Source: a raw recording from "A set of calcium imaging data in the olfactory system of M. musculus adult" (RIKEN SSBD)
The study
In vivo two-photon GCaMP imaging at several levels of the adult mouse olfactory system, comparing activity during nasal airflow (natural breathing, artificial sniffing or continuous flow) and during odours.

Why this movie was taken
It is one trial of many in a series on mechanosensory (airflow) responses, not chosen for what it shows and possibly uneventful. It films cell bodies of olfactory sensory neurons in the olfactory epithelium; the site and an unnamed odour are inferred from the folder name 'OE_odor'. GCaMP (variant not recorded) brightens when calcium rises. Artificial sniffing is inferred at one cycle per 0.6 s. Stimulus times are not recorded; odour onset is estimated at about 49 s from sampled trials of the series, so is unsure. Both panels show the same 509 x 24 µm strip, 0.66 µm per pixel. Top: fluorescence in gray, fixed contrast, lightly smoothed. Bottom: dF/F against the 42-47 s mean, blurred, detector offset not subtracted: black no change; red, yellow, white increasing rises; blue, cyan falls. There are 282 frames, 0.106 s apart, each the mean of 3 scans, covering 30.0 to 59.8 s of a 60 s recording. No motion or bleaching correction; airflow may move the tissue.

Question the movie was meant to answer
Does fluorescence in these cell bodies change during artificial sniffing or around the presumed odour period, and if so where, when and in which direction?

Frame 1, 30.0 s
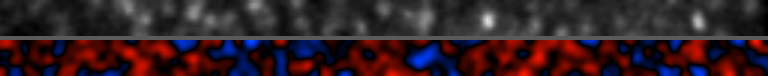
The strip most likely crosses a packed layer of olfactory sensory neuron cell bodies, each a bipolar cell with a dendrite ending in mucus-bathed cilia and an axon running to the olfactory bulb. From other work, each mature neuron expresses essentially one odorant receptor type (PMC5086798). Receptor activation raises ciliary cAMP through Golf and adenylyl cyclase III, opening cyclic nucleotide-gated channels; calcium entry and calcium-activated chloride efflux then depolarise the cell, and spiking brings calcium into the soma, where GCaMP reports it. Some odorant receptors also sense mechanical stimuli through the same cAMP cascade (PMC7198493), so airflow alone could excite these cells. The trial asks whether artificial sniffing or the presumed odour changes somatic calcium. Because neighbouring cells usually carry different receptors, an odour response might be scattered.

No neuron stands out as responding yet. The epithelium leans weakly above its later baseline, with about 70% of the quiet tissue raised, by roughly 3% on average, and falls scattered between. Many somata are dim, while two stand out as compact bright spots; they may hold more GCaMP or more resting calcium, which one frame cannot separate. Since the comparison baseline lies 12 s later, this lean could be part of a sniff-linked change, a slight tissue displacement or a slow drift, and one frame cannot assign it.

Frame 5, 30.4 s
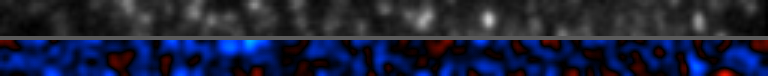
Fluorescence falls slightly along almost the whole strip of sensory neurons over about 0.4 s: patches above baseline shrink frame by frame until most of the epithelium lies weakly below it. The drop, from about 3% above baseline to about 4% below, includes the dim tissue between somata, with no sharp front or single responding cell.

Neighbouring neurons usually express different receptors, so such a uniform shift is unlikely to be receptor-specific. If many cells share airflow sensitivity, calcium pumps and exchangers could be clearing a small common load between sniffs. But the tissue could equally be moving in depth with airflow, since the rightmost bright soma dims and earlier carried a rise beside a fall, as a slightly displaced cell would. A drift in overall signal is also possible. The interval is shorter than one presumed 0.6 s sniff cycle, so rhythmic recovery remains untested.

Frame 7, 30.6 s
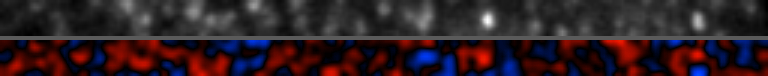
Fluorescence across the sensory neurons swings back up within about 0.2 s: the epithelium goes from mostly below baseline, through an uneven mixture, to mostly weak rises. With the opening rise and the later fall, this makes one up-and-down cycle in 0.6 s, matching the presumed sniff period. A single cycle cannot establish a rhythm, but the swing of about 5% in the quiet tissue is shared along the strip, which independent flicker would not be.

If airflow excites many neurons together, mechanically triggered cAMP signalling and spiking could add a little somatic calcium with each sniff. The evidence leans at least partly toward tissue movement: the brightest soma brightens with a fall on one side, the rightmost bright soma again pairs a rise with a fall, and the neighbouring cell cluster dims and blurs while most of the strip rises. Airflow shifting cells through the focal plane would do this at the same rhythm. The return upward weakens steady drift or bleaching as the explanation.

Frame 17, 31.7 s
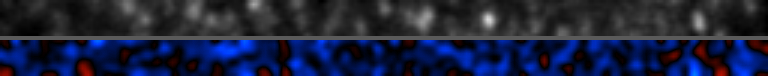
The sensory neurons pass through nearly two further shared cycles. The shared rise fades to a low by 31.1 s, returns by 31.3 s, then sinks until fluorescence lies below baseline along nearly the whole strip by 31.7 s, dim tissue included. No soma brightens and then decays as an odour- or pressure-excited neuron should.

The lows at about 30.4, 31.1 and 31.7 s are spaced by one presumed sniff, so the 0.6 s rhythm now rests on successive cycles, although the middle low is shallower. Each upswing takes only one or two frames and the fall about 0.4 s. Repeated weak calcium loading and clearance could give that shape, but so could tissue shifting in depth as air is drawn and released.

The rise beside a fall at the rightmost bright soma recurs through both raised and low phases, so it probably marks a lasting offset of roughly 0.2 µm from the cell's later baseline position; I gave it too much weight as evidence of sniff-timed movement.

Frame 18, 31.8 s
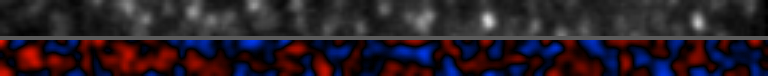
Fluorescence across the sensory neurons recovers from its broad low within one 0.1 s frame, leaving weak rises and falls intermixed. The rebound is uneven: rises predominate toward the left end, while the middle and right stay mixed. The rises form irregular patches that extend through dim tissue rather than outlining particular somata, so no neuron can be singled out as responding.

A fresh, weak calcium load from sniff-driven spiking could lift many cells this fast, since GCaMP brightens faster than it dims. Somatic GCaMP signals usually decay over several hundred milliseconds, however, and these lows are reached within about 0.4 s, so tissue displacement explains the dip and rebound at least as easily. The unevenness hints at a local offset on top of the shared change. The rebound comes about one presumed sniff after the upswing near 31.2 s and two after the one at 30.6 s, so it continues the rhythm without saying whether calcium or movement causes it.

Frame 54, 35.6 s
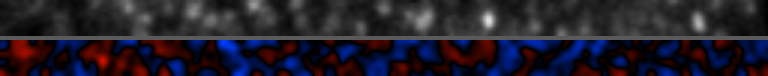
The sensory neurons show no discrete response over these 4 s: no soma brightens and decays, and the bright cells keep their appearance. The shared rise and fall continues throughout, swinging by about 4% once every presumed 0.6 s sniff, so the epithelium looks mostly raised or mostly lowered depending on the moment within the cycle.

Beneath it lie slower regional offsets. Averaged over whole cycles, the left end stays about 1% higher than the rest of the quiet tissue, and the cell cluster left of the brightest soma stays 4–6% below its later level. Bleaching alone would not put neighbouring regions on opposite sides of the rest. Slow tissue displacement would, and seems likeliest; gradual changes in resting calcium are possible, with the cluster's cells perhaps holding less calcium now than at 42–47 s. The leftward rises at 31.8 s therefore belong partly to this lasting offset rather than to the rebound, and the cluster's low level at 30.6 s is only partly sniff-timed.

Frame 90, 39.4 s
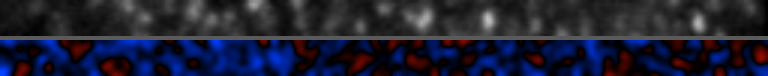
The sensory neurons keep up the shared cycle at about one swing per presumed 0.6 s sniff, with no discrete response. Fluorescence is broadly low at, for example, 37.6 and 38.2 s and raised again at 37.8 and 38.4 s, so the near-uniform low at 38.2 s is one trough of the cycle. Averaged over whole cycles the strip holds level, about 1% below its later baseline, with the left end losing its slight excess.

The cluster beside the brightest soma changes more slowly: it lies about 4.5% below its later level until about 37 s and then approaches it by 39 s. No soma brightens and decays. One group moving while the rest holds level fits slow tissue displacement, though a weak change in the cluster's resting calcium remains possible. A steady level across more than six sniffs also argues against bleaching, and against airflow-driven calcium building up from sniff to sniff.

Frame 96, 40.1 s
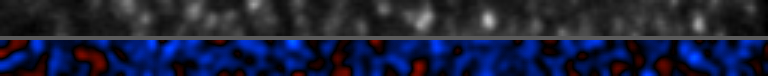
The sensory neurons pass through a shared rise and fall lasting about one presumed sniff: the epithelium starts mostly below baseline, rises broadly by 39.7 s, holds weakly to 39.8 s, then returns to a low by 40.0–40.1 s. It is one more cycle of the rhythm present since the start and fits airflow linkage, though sniff timing is unrecorded.

Tissue movement probably accounts for much of it. The cluster left of the brightest soma blurs and dims while most of the strip rises, then regains its two-lobed form as the strip falls; the brightest soma does the reverse, becoming brighter and rounder before fading. Such opposite changes suit cells moving through focus. Sniff-driven calcium entry could still contribute, but somatic GCaMP usually clears more slowly than this.

The same pairing of a dimmer, blurred cluster with a brighter neighbour appeared at 30.6 s, so that moment too probably had a sniff-timed movement component on top of the cluster's slow offset.

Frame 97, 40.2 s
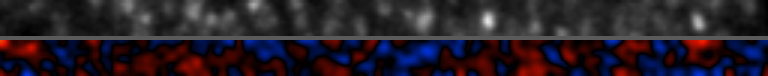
The sensory neurons swing upward together again: within one 0.1 s frame the epithelium goes from mostly below baseline to a majority of weak rises, including dim tissue between somata. This comes about 0.5 s after the broad rise at 39.7 s, one presumed sniff within the frame spacing, so the rhythm continues with the steep rise it has shown since 30 s.

The same opposite changes return. The cluster left of the brightest soma loses its sharp two-lobed form and sinks below baseline, while the brightest soma and the rightmost bright soma become brighter and more compact, each by more than 10%. Cells shifting through the focal plane with each sniff would do this; calcium entry alone would not blur one group as it sharpens another.

Sniff-driven spiking could still add a small shared calcium rise, but no soma stands out from the movement, and the presumed odour is still about 9 s away.

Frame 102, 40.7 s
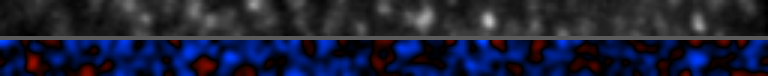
The sensory neurons complete another shared cycle. Weak rises persist until 40.4 s, longest on the left, then give way to a broad low across cells and dim tissue by 40.6–40.7 s. The previous low came at 40.0–40.1 s, so the two lie one presumed sniff apart, in step with the earlier lows.

The focal shift also repeats: the cluster left of the brightest soma stays blurred and below baseline to 40.4 s, then sharpens and regains its brightness by 40.6 s as the brightest soma fades. Airflow probably moves the epithelium back and forth through the imaging plane; sideways movement is slight, at under about 0.1 µm, so the change is mainly in depth. The 42–47 s reference averages several such cycles, so values on both sides of it need not mean excitation and inhibition. Somatic calcium rarely clears within about 0.2 s, so any sniff-driven calcium signal is probably minor here, though not excluded.

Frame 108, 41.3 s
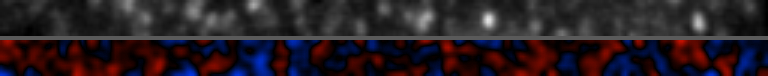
The sensory neurons go through a further shared cycle and begin the next upswing. The epithelium leaves its low within one frame, stays mostly weakly raised to 40.9 s, breaks into a mixture, sinks to a low at 41.1 s and is mostly raised again by 41.3 s.

Counted from 30 s, the lows average 0.60 s apart, so the rhythm matches the presumed artificial sniff; the slightly shorter gaps in this run reflect the 0.1 s frame spacing. Companion trials of the same strip show the cycle at the same phase of the recording clock, which the mouse's own breathing would hardly do, so the airflow apparatus most likely drives it.

The brightest soma is again strongest during upswings and fades at the low, while the neighbouring cluster looks sharper at the low, though less strikingly than before. The rightmost bright soma's rise is gone by 41.0 s, too brief for a typical somatic calcium transient. Movement through focus remains likeliest, with a small calcium component possible.

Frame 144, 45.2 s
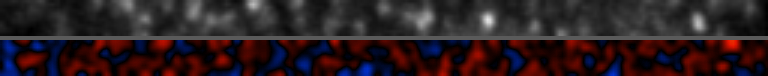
The sensory neurons show no discrete response over these 4 s: bright somata and the cluster beside the brightest one keep their form, and no cell brightens and decays. The shared cycle continues once per presumed 0.6 s sniff, with broad rises at, for example, 42.6, 43.8 and 44.4 s and lows between them at 43.0, 43.6, 44.2 and 44.8 s. The stronger patch beyond the rightmost bright soma at 45.2 s appears only once.

Most of this stretch falls within the 42–47 s reference, so the quiet tissue now averages close to zero and the swings fall on both sides of it. The cluster, 3–5% lower for much of the earlier recording, now sits at its reference level, as expected if its slow offset was a displacement that has settled.

These neurons therefore show no clear excitation before the presumed odour. Each sniff moves the signal by about the same amount, without growing or fading over many cycles; tissue movement still explains the shared fluctuations best.

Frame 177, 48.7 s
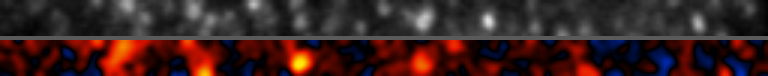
A sparse subset of sensory neurons becomes active between 48.3 and 48.7 s, the first discrete rises in this movie. A formerly dim soma midway between the left end and the brightest soma brightens in place as a compact spot, and the lower lobe of the cluster beside the brightest soma rises with it; both leave baseline at about 48.4 s. Two sites farther left follow by 48.5 s, one an elongated patch that may contain several cells, and a weaker rise begins in a cell to the right of the brightest soma. The brightest and rightmost bright somata show no comparable rise.

Until then the epithelium shows only its shared sniff-paced fluctuation, last low at 48.3 s. The new rises are stronger, keep climbing over several frames and lack matching falls alongside, so movement alone explains them poorly, although some left-hand cells change shape slightly.

Given the uncertain onset near 49 s, this is probably the start of the odour response: cells whose receptors bind the odour depolarise and spike, loading their somata with calcium, while neighbours stay quiet. It rests on only three or four frames, so persistence is the test.

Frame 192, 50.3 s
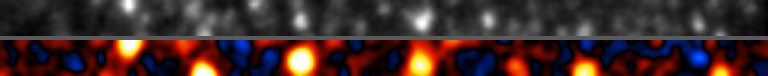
A scattered subset of sensory neurons now holds a sustained calcium rise, so the activation suggested at 48.7 s passes the persistence test, and most responders are still climbing. The soma midway between the left end and the brightest soma passes the top of the display range by about 49.9 s. The two left-hand sites and the cluster's lower lobe also keep strengthening, as do the cell to the right of the brightest soma and one beyond the rightmost bright soma. The earlier elongated patch condenses mainly onto one soma.

These six leave baseline within about 0.4 s of one another but climb at very different rates, so differing strength of drive explains the slower cells better than later odour arrival. The rises continue through both raised and low phases of the shared fluctuation, arguing against movement. Odour-driven cAMP signalling and repeated spiking probably load these somata faster than they clear calcium. Their scatter suits receptor-specific odour responses better than general airflow sensitivity, though odour timing remains unrecorded.

Several fainter sites also lift, clearest between the two left-hand responders and at the edge beyond the cluster. The quiet tissue gains about 2% on average, perhaps out-of-focus signal from active cells. The two originally bright somata do not respond; the rightmost dips with each low, more likely from movement than inhibition.

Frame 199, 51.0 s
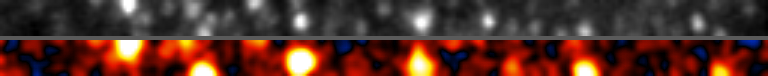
The activated sensory neurons go on gaining calcium through this 0.7 s, with no decay. The right-hand responder climbs from about 65% to 85% above baseline, and the soma midway between the left end and the brightest soma still brightens in the raw fluorescence although its relative change exceeds the display range. The two left-hand sites, the cluster's lower lobe and the cell beyond the rightmost bright soma all stay raised.

The background keeps its shared fluctuation, raised at 50.4 and 50.6 s, lower at 50.8 s and raised again by 51.0 s. A fainter site between the two left-hand responders strengthens with those raised phases but stays about 20% above baseline in the lows, so it is probably a weakly activated or partly out-of-focus neuron modulated by movement. Similar faint rises persist just right of the brightest soma and at the edge beyond the cluster, and one strengthens just left of the midway soma. Probably odour-driven spiking continues to outpace calcium clearance in strongly and weakly driven cells alike.

The rightmost bright soma's dip at 50.3 s vanishes by the next frame, again favouring movement over inhibition.

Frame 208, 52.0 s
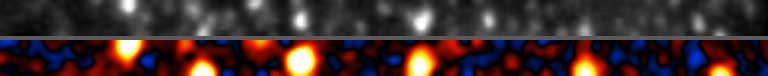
The activated sensory neurons reach a calcium plateau during this second, now more than 3 s after the first rises. The strongest somata gain little further and the right-hand responder stops climbing. Sustained odour-driven spiking balanced by calcium clearance is the likeliest cause, though slow clearance alone could also hold the signal up.

Around them the shared fluctuation continues: raised at 51.0 s, low by 51.3–51.4 s, raised again at 51.6 s and low from 51.8 s, one presumed 0.6 s sniff apart.

Cells follow it in opposite senses. The brightest soma, the right-hand responder and the faint site between the left-hand responders strengthen in raised phases, whereas the responder beyond the rightmost bright soma tends to weaken then and recover in the lows; the rightmost bright soma's dips recur mainly in the lows. Movement through focus explains this better than alternating excitation and inhibition. The faint site still stands about 23% above baseline in the low at 52.0 s, so it is a real weak responder; the patch beside it nearly vanishes then and is less secure.

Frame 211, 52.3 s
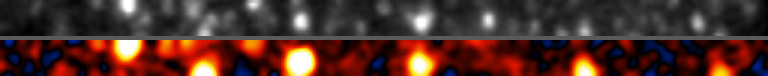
The activated sensory neurons keep their calcium high while the surrounding epithelium enters another shared upswing: an uneven mixture at 52.0–52.1 s gives way to weak rises on the left by 52.2 s and across most of the strip by 52.3 s, dim tissue included. This follows the raised phase at 51.6 s by about one presumed sniff, so the rhythm continues beneath the probable odour response.

The opposite-sense changes repeat. The faint site between the left-hand responders and its neighbouring patch strengthen together and the right-hand responder brightens, while the responder beyond the rightmost bright soma weakens and that soma's dip disappears. Tissue moving through focus explains this best; a small sniff-driven calcium rise could add to it. The faint site was already raised in the preceding low, so its weak activation does not depend on this upswing, whereas its neighbouring patch regrows almost from baseline and remains doubtful.

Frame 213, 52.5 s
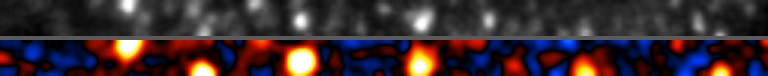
The activated sensory neurons keep their calcium high while the rest of the epithelium falls from its raised phase into a low within 0.2 s. Weak rises already break up at 52.4 s, and by 52.5 s falls are widespread, especially in the middle and right, dim tissue included. The previous low began near 51.8 s, so the roughly 0.6–0.7 s spacing still fits the presumed sniff.

The faint pair between the left-hand responders fades to about 10% or less in step with this fall, too quickly for typical somatic calcium clearance, so movement sets much of its apparent size at any moment. The cluster beside the brightest soma regains its two-lobed form, and the rightmost bright soma's dip returns, as at earlier lows. The responder right of the brightest soma weakens by about 20 percentage points while the one beyond the rightmost bright soma strengthens. Each keeps the sense in which it followed the sniff before any odour response, which again points to movement through focus rather than adaptation. Odour-driven spiking, or slow calcium clearance, probably sustains the strong responders.

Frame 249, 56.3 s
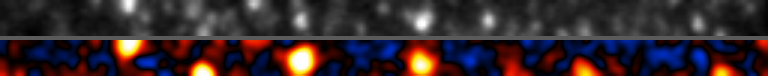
The activated sensory neurons begin to lose calcium, unevenly and slowly, the first sustained decline since they were recruited. Averaged over each sniff, the responder right of the brightest soma falls fastest, from the start of this interval, to about 40% of its largest rise by 56.3 s. The one beyond the rightmost bright soma falls to just over half, flattening after about 54.5 s. The faint site between the left-hand responders drops to about a third, and the other faint sites fade too. The cluster's lower lobe, the midway soma and the left-hand sites keep roughly two-thirds to four-fifths of theirs, some still above the display range.

Because separate cells fall over a similar period, reduced spiking is the likely cause. The odour may be ending, or the cells may be adapting: in other work, calcium–calmodulin inhibits the ciliary cyclic nucleotide-gated channels (PMC7198493), limiting the drive. Without odour timing these cannot be separated. Weakly driven cells would be expected to fade first, as the right-hand pair and the faint sites do. The slight extra rise of tissue fluorescence also subsides. No new cell is recruited, and the 0.6 s fluctuation continues.

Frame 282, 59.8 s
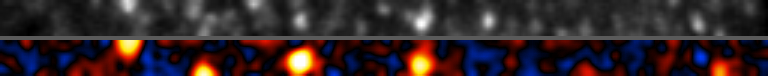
The activated sensory neurons continue to lose calcium slowly and unevenly, and the strong responders are still raised when the recording ends, about 11 s after the first rises. The responder to the right of the brightest soma falls furthest, to about a quarter of its largest rise, while the one beyond the rightmost bright soma keeps a little under half. The left-hand sites keep about half and two-thirds, and the cluster's lower lobe about two-thirds, changing little at the end. The soma midway along the left half stays above the display range, but its raw fluorescence shows that it too has lost roughly 40% of its rise. Most faint sites are back near baseline.

The lows at 57.3 and 58.0 s are troughs of the continuing sniff-paced fluctuation and deepen the fall only briefly. Falling spike output is probable, from odour ending or adaptation; slow clearance could prolong the signal either way.

Overall, the trial shows sustained calcium rises in scattered neurons around the presumed odour period, fitting receptor-specific activation. Sniffing moves the whole strip's signal every 0.6 s, but no convincing calcium response to it separates from movement, and the brightest soma never joins.

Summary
Olfactory sensory neurons turn odour binding into cAMP, channel opening and spiking, and the resulting calcium entry brightens GCaMP in the soma. Each mature neuron is known to express essentially one receptor type (PMC5086798), so neighbours can respond differently.

From 30 to about 48.3 s the neurons showed no discrete response. The whole epithelium, dim tissue included, rose and fell by about 4% once every 0.60 s, and this continued to the end of the recording. Companion trials of the same strip show the cycle at the same phase of the recording clock, so the artificial sniff most likely drives it. One cell cluster blurs as its neighbours brighten, and a few cells follow the cycle in the opposite sense, which points mainly to tissue moving through focus.

Between 48.4 and 48.8 s six scattered somata began to gain calcium, at different rates, and reached a plateau at about 51–52 s, probably through odour-driven spiking. Several fainter sites rose weakly and the quiet tissue gained about 2%, while most neighbours, including the brightest soma, did not join. From about 52.5 s calcium fell slowly and unevenly, through odour ending or adaptation. The six were still raised at 59.8 s. The same cells respond in three companion trials.

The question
The movie answers partly. Around the presumed odour period the answer is clear: fluorescence rises in a scattered minority of somata, starting at about 48.4 s, is sustained at 51.0 s and is only partly reversed by 59.8 s. The frames at 30.0, 35.6 and 41.3 s lack these rises. No convincing calcium decrease appears; the rightmost bright soma averages about 3–4% lower after onset, little more than its earlier slow drift. Attributing the rises to odour remains an inference, because stimulus timing is unrecorded.

For artificial sniffing, fluorescence does change, strip-wide and in both directions with each 0.6 s cycle, but movement explains it best. Whether calcium changes is unresolved, since a small airflow-driven signal could be hidden within it.

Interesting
1. The responder right of the brightest soma falls to about a quarter of its largest rise by 59.8 s, while the soma midway along the left half keeps about 60%. Companion trials give the same ranking, so the difference is secure; receptor affinity, adaptation or calcium clearance could cause it. Trials at several concentrations with logged odour timing, motion correction and unclipped traces would test it.

2. Four of the six strong responders were dim beforehand, whereas the two originally bright somata never joined. Bright cells could hold more GCaMP, have higher resting calcium or carry receptors that do not bind this odour. The cluster's lobe and one left-hand site were fairly bright beforehand and did respond, so any link is a guess. An odour panel, a calcium-insensitive co-label and an adenylyl cyclase activator would help.

3. Unclipped responders do fluctuate with each sniff during the plateau, but the measurable ones keep the sense they had before the response, some with and some against the strip, so movement is the likelier source. Slow somatic clearance may smooth any pulsed calcium input that spikes still carry. Confidence is moderate. Faster imaging in a volume, or spike recording with logged airflow comparing sniffing and continuous flow, would test it.

